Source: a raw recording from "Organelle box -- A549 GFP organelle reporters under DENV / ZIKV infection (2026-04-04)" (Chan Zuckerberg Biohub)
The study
Live human lung adenocarcinoma cells (A549), each well carrying one GFP-tagged organelle marker, were imaged in 3D every 6 h on a spinning-disk confocal, uninfected or infected with Dengue or Zika virus. For this marker there is one well per condition, with 9 fields each.

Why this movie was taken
It is one uninfected control field (well C4) from a collection made to follow organelle markers over time with and without infection; nobody chose it for what it shows. Left panel: GFP-tagged RPL36, a marker for ribosomes, as a maximum projection that may not span the cells' whole depth, reduced in size and shown with gamma 0.7; the brightest parts can saturate. Right panel: the same field in label-free phase, a single plane, reconstructed from brightfield. No nuclear or membrane channel is shown. Five frames at 0, 6, 12, 18 and 24 h after the first frame; 0.352 µm per pixel, so each panel is about 210 µm wide. Filming began a few hours after virus was added to the infected wells; this well received none. Contrast is fixed; bleaching, drift and focus are uncorrected. Cells can move, divide or detach unseen between frames, and fields of one well may overlap.

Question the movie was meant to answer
Without virus, where is the RPL36 signal in the cells, and do its distribution or brightness, or the cells' number, shape or arrangement, change over 24 h?

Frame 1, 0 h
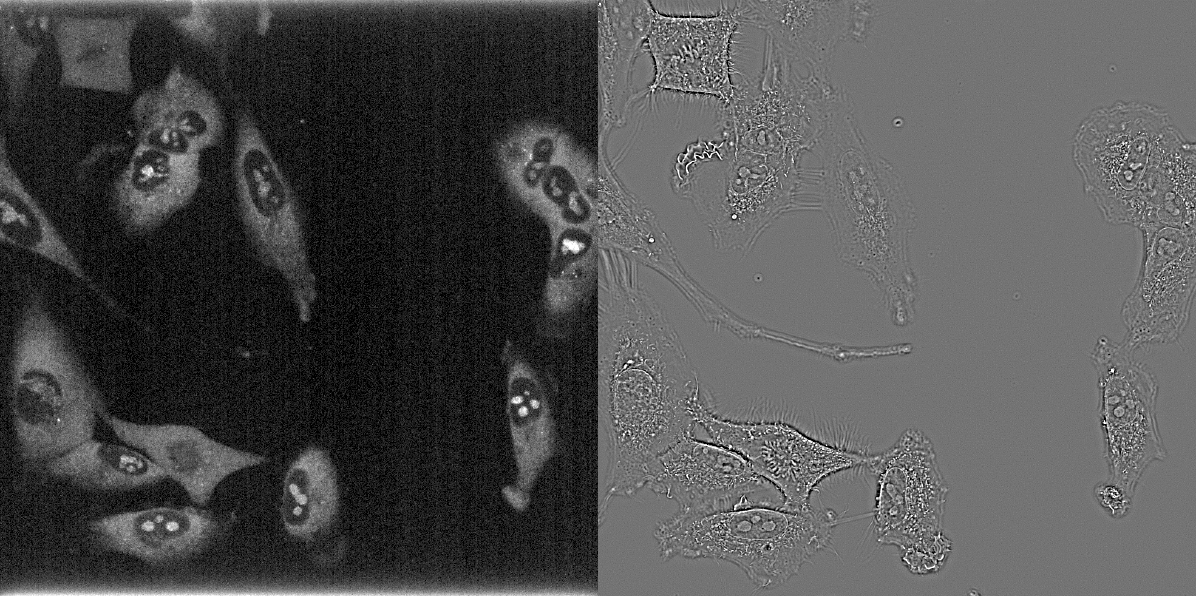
Each of these A549 cells is running a ribosome production line, and RPL36-GFP marks both of its ends. RPL36 is a large-subunit protein: it is made in the cytoplasm, imported into the nucleus, built into pre-60S particles in the nucleolus, then exported to join translating ribosomes. The series asks whether this distribution holds for 24 h without virus, as a baseline for Dengue and Zika, which depend on host ribosomes.

Most cells are in the expected interphase state: RPL36 fills the cytoplasm, is sparse in the nucleoplasm and concentrates in one to several nucleoli, which phase also shows as dense bodies. Nucleolar signal varies between neighbours, perhaps through differences in tagged-protein level, ribosome synthesis or focal depth. Some nuclei look lobed or divided: at the right edge, several RPL36-poor compartments, each with nucleolar signal, lie close together. Phase gives the uppermost two compartments one continuous oval outline, so they are probably one nucleus crossed by ribosome-rich cytoplasm in a fold; whether these closely packed nuclei share a cell is unclear without a membrane marker.

Two angular cells, one at the top and one in the lower cluster, are in mitosis, when the nuclear envelope and nucleoli disassemble. Phase shows their chromosomes as short rods, lined up in a plate in the upper cell and spread in a rosette in the lower one, and RPL36 is reduced where they lie. Fine retraction fibres fringe both cells. The culture is sparse and adherent, with open substrate and elongated cells, one trailing a long, thin process.

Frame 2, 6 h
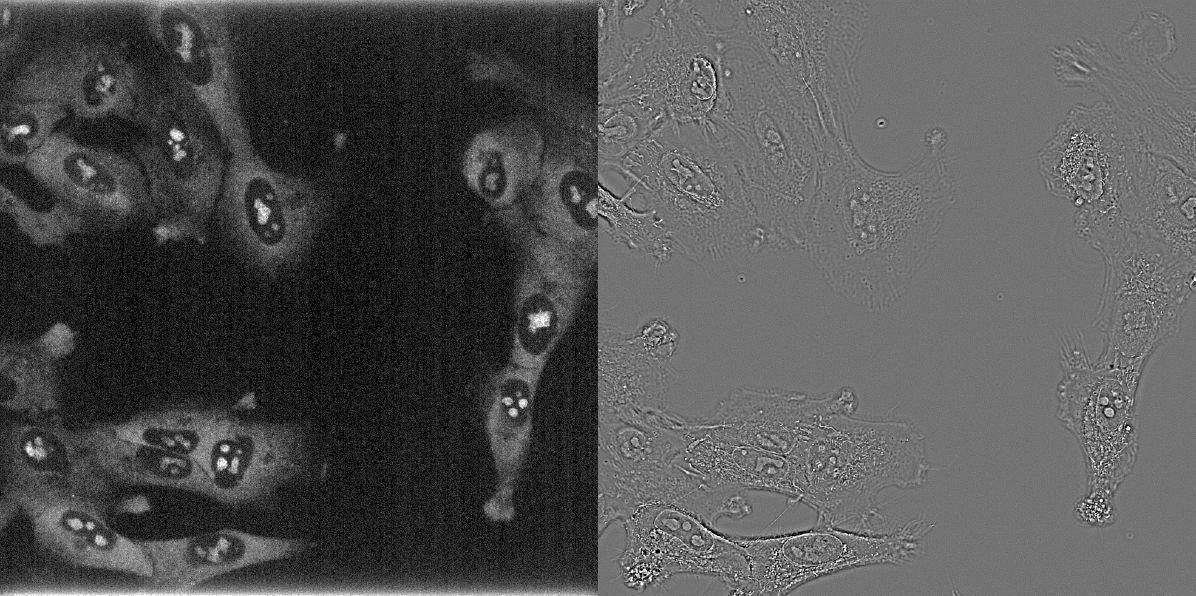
Both mitoses are over, and every cell with a visible nucleus is now in interphase: RPL36 is again excluded from the nucleoplasm and concentrated in nucleoli. In the lower cluster, where the angular mitotic cell lay, two nuclei sit side by side across a fine dark seam, but they are probably not a daughter pair. The lower one carries the same nucleolar pattern as the interphase cell that lay beside the mitosis at 0 h: a curved nucleolus wrapped around a round one, with a small body at the opposite end of the nucleus. At most the upper nucleus is a daughter. Neither division's daughters can be assigned, but with no nucleus lacking nucleoli in view, any that remain have rebuilt them within 6 h, as expected once the nuclear envelope re-forms and rRNA transcription resumes.

The cell at lower right keeps its several round nucleoli and tail, a second sign that nucleolar layout can persist for hours. The cell above it, with one large nucleolus, now forms a separate elongated body, which weakens the idea that this group shared one cytoplasm.

The cells are migrating: the upper cluster has spread and filled in, one cell extends a broad lamella, and the long thin process is gone. RPL36 looks dimmer where cells flatten, probably from reduced thickness rather than ribosome loss.

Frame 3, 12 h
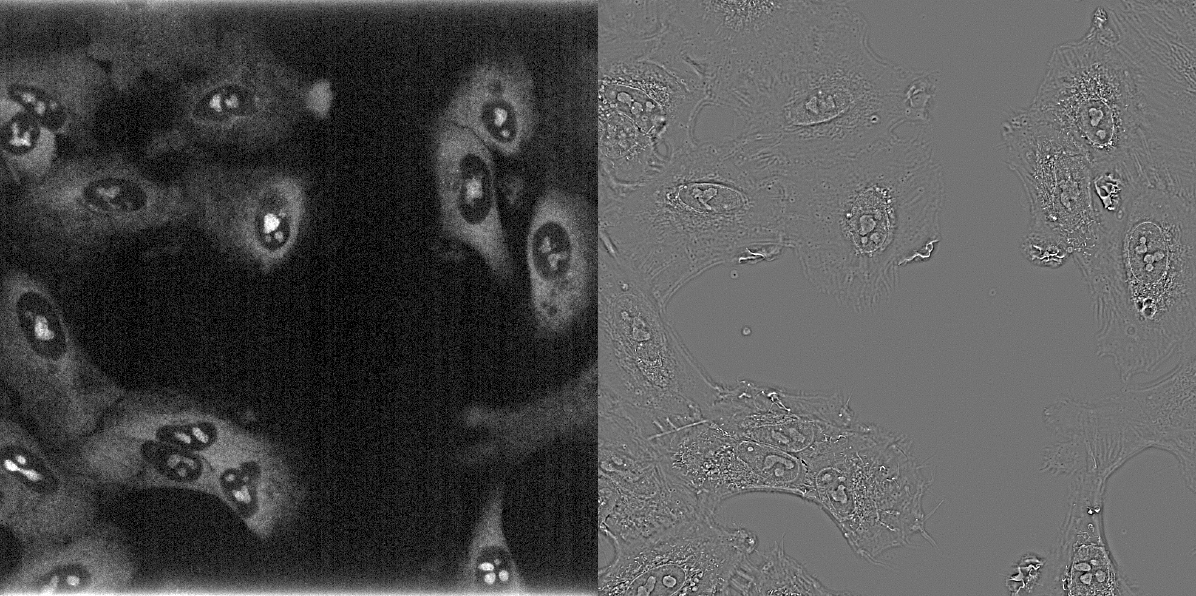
The interphase cells keep RPL36 in cytoplasm and nucleoli, sparse in nucleoplasm, while they rearrange by migration, and no mitotic figure is visible. The chain at the right has come apart: a cell with several round nucleoli, probably the same one as before, lies about 60 µm farther down, on the side its knobbed tip pointed to, with phase showing a thin strand reaching back toward a fan-shaped lamella. That fits crawling with delayed rear release, though the path is unseen.

In the lower cluster the two adjacent nuclei nearly overlap in RPL36, but phase still traces a continuous border between them that runs on between the cell bodies, so they belong to separate cells. The lower one keeps its curved nucleolus around a round body. The upper one's two nucleoli have brightened by about 60% since 6 h while its neighbour's stayed dim, so its nucleolar RPL36 has probably built up, through renewed subunit assembly or a more compact nucleolus; the steady neighbour argues against a change in illumination.

The central spread cell shows RPL36 mainly around its nucleus, while phase reveals a much wider lamella, supporting the thickness explanation. At the right, a cell has small RPL36-free holes below its nucleus that match refractile vesicles in phase, probably vacuoles or lipid-rich bodies that exclude ribosomes.

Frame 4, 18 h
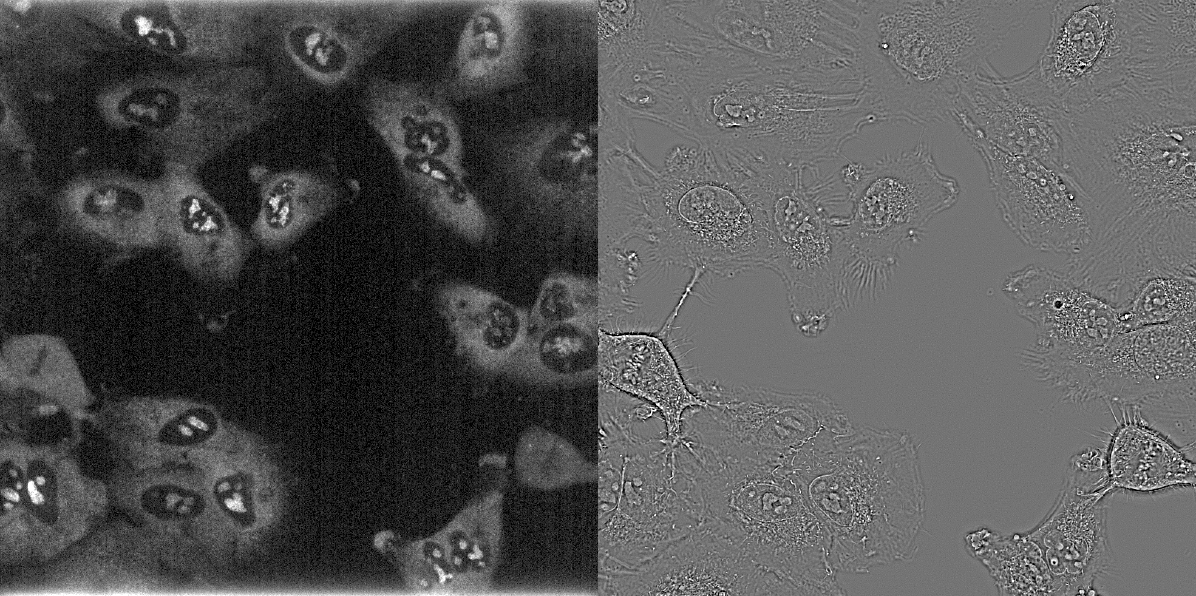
The culture is dividing again: two angular cells, one at the left edge and one at lower right, have lost their nuclei and nucleoli and are in mitosis. RPL36 fills each almost uniformly except for a dark line, clear in the left cell and fainter in the right. In both, phase shows a row of short rods there, so the line is a chromosome plate excluding ribosomes. Their margins are thick and sharply contracted, with attachment fibres.

More nuclei are in view than at 12 h, probably from division plus immigration. Where the central cell with the very bright nucleolus lay, two neighbours now carry similarly bright, multipart nucleoli, and phase shows a short straight strand between them. They could be its daughters, since nucleoli usually reform as several bodies and later fuse (PMC6879204), but the division is unseen and the strand could be an ordinary cell contact.

In the lower cluster the two adjacent nuclei have moved almost 30 µm apart, each with its own nucleolar pattern, as expected of separate cells. At upper right, two closely packed nuclei are lobed, with small side compartments, unlike the smooth ovals there before, and near the bottom a nucleus has a scalloped outline in phase too, so its lobing is real; deformation, abnormal division or replacement by other cells could explain these. Interphase cells keep the same RPL36 distribution.

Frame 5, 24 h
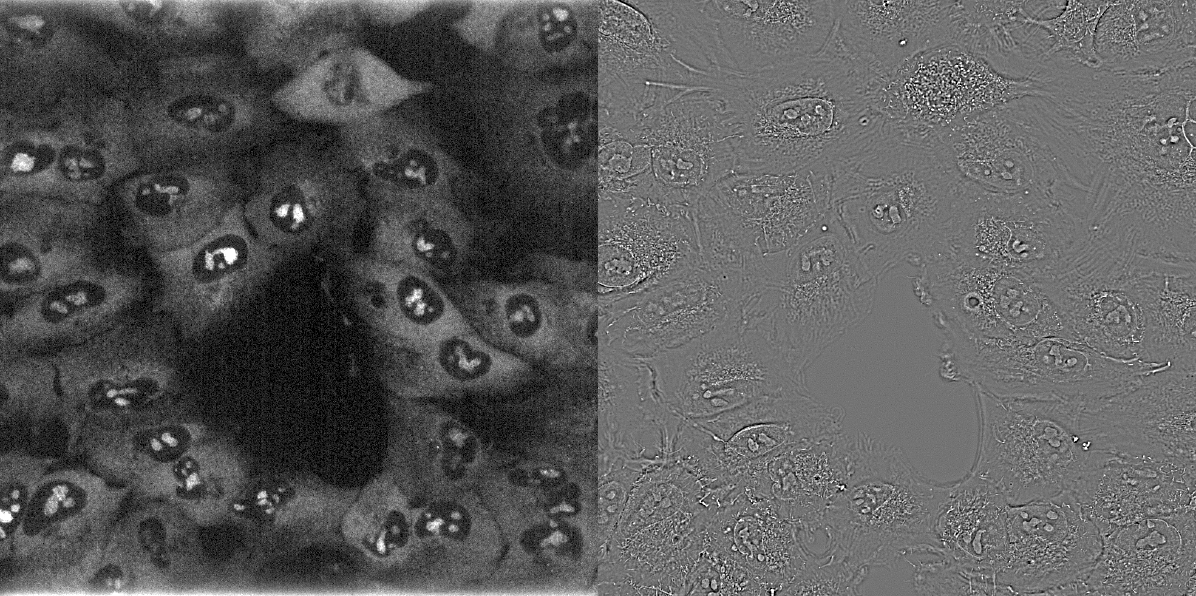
The A549 cells have nearly closed the open substrate by spreading, migrating and multiplying. About 30 nuclei are now in view, up from about 20, more than the two probable mitoses at 18 h could supply, so immigration or unseen divisions must contribute. Both mitotic figures are gone, though their daughters cannot be assigned. A new candidate lies at the top: RPL36 is bright through its thick body, and a textured central patch replaces clear nucleoli, so it is probably in or near mitosis.

One gap remains. Part of its edge is a smooth concave arc, suggesting tension, perhaps from actin cables, while RPL36-poor strands beside it are probably residue left by retracting cells.

The two neighbours with very bright nucleoli remain adjacent, and their nucleoli form fewer, larger masses, which fits fusion after division. Several nuclei, at upper right and along the bottom, are lobed or fragmented, without virus. Otherwise interphase RPL36 keeps its nucleolar and cytoplasmic distribution over 24 h; crowding is the main change.

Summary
RPL36-GFP joins large ribosomal subunits as they are assembled in nucleoli, then travels with them to the cytoplasm for translation. In these uninfected A549 cells, both pools persist through 24 h while nucleoplasm stays sparse in RPL36. The images show this steady distribution, not the rate of ribosome production. Nucleolar layout can also last: one nucleus in the lower cluster keeps a curved nucleolus wrapped around a round one from 0 to 18 h. Division interrupts the pattern: two mitotic cells at 0 h and two at 18 h lack nuclei and nucleoli, and RPL36 spreads through their cell bodies but is reduced where phase shows chromosomes. By 6 h both early mitoses are over and every nucleus in view has nucleoli, though no daughters can be assigned. Another candidate, in or near mitosis, appears at 24 h. Between divisions the cells crawl and spread; from 6 to 12 h the chain at the right breaks up, and RPL36 is faint in thin lamellae, probably because little cytoplasm lies there. By 24 h the sparse culture has become a nearly continuous sheet around one gap.

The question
Partly answered. In interphase cells, RPL36 is in the cytoplasm and most concentrated in nucleoli, and all five frames show no lasting redistribution. Nucleolar number, shape and brightness vary between cells, and signal is weaker where cells spread, but no culture-wide brightness trend is evident: typical nucleolar signal stays within about 10% across the series, and the field brightens mainly because more of it is covered. Thickness, focus and bleaching prevent a firm conclusion about ribosome amount. Visible nuclei rise from roughly 15 at 0 h to about 30 at 24 h, mostly after 12 h, and cells grow from covering about half the field to over nine tenths. Division and immigration cannot be separated at 6 h intervals. Two other fields of the same well fill in similarly and keep the same distribution, but one well cannot show typical variation.

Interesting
1. Several nuclei are lobed or appear fragmented without virus, and such nuclei also appear at 24 h in two other uninfected fields of this well, so they cannot by themselves be read as infection. A scalloped phase outline at 18 h shows some lobing is real; at 0 h one apparently divided nucleus has a single oval outline, so ribosome-rich cytoplasm in folds may mimic fragmentation. Missegregation, deformation or crowding could cause the rest. Nuclear-envelope and DNA labels with frequent imaging would distinguish these, and other wells would give the background rate.

2. Two neighbours carry similarly bright, multipart nucleoli at 18 h, with a short strand between them, and fewer, larger masses at 24 h. They could be sisters inheriting similar tagged-protein levels or ribosome synthesis, with nucleoli fusing afterwards, as known after mitosis in human cells (PMC6879204). Kinship is a guess. Lineage tracking, a second nucleolar marker and nascent-rRNA labelling would test it.

3. The mitotic cells at 0 and 18 h stay angular, tethered by fibres, although three already have chromosome plates and the fourth a rosette, so they are not simply caught before rounding. An angular cell with a plate also occurs in another field of this well. Most adherent cells reduce adhesion and round up for mitosis (PMC10104879); residual adhesion may limit rounding here. Mitosis is nearly certain; the adhesion role is speculative. Imaging chromosomes and focal adhesions every few minutes, with altered adhesion, would test it.

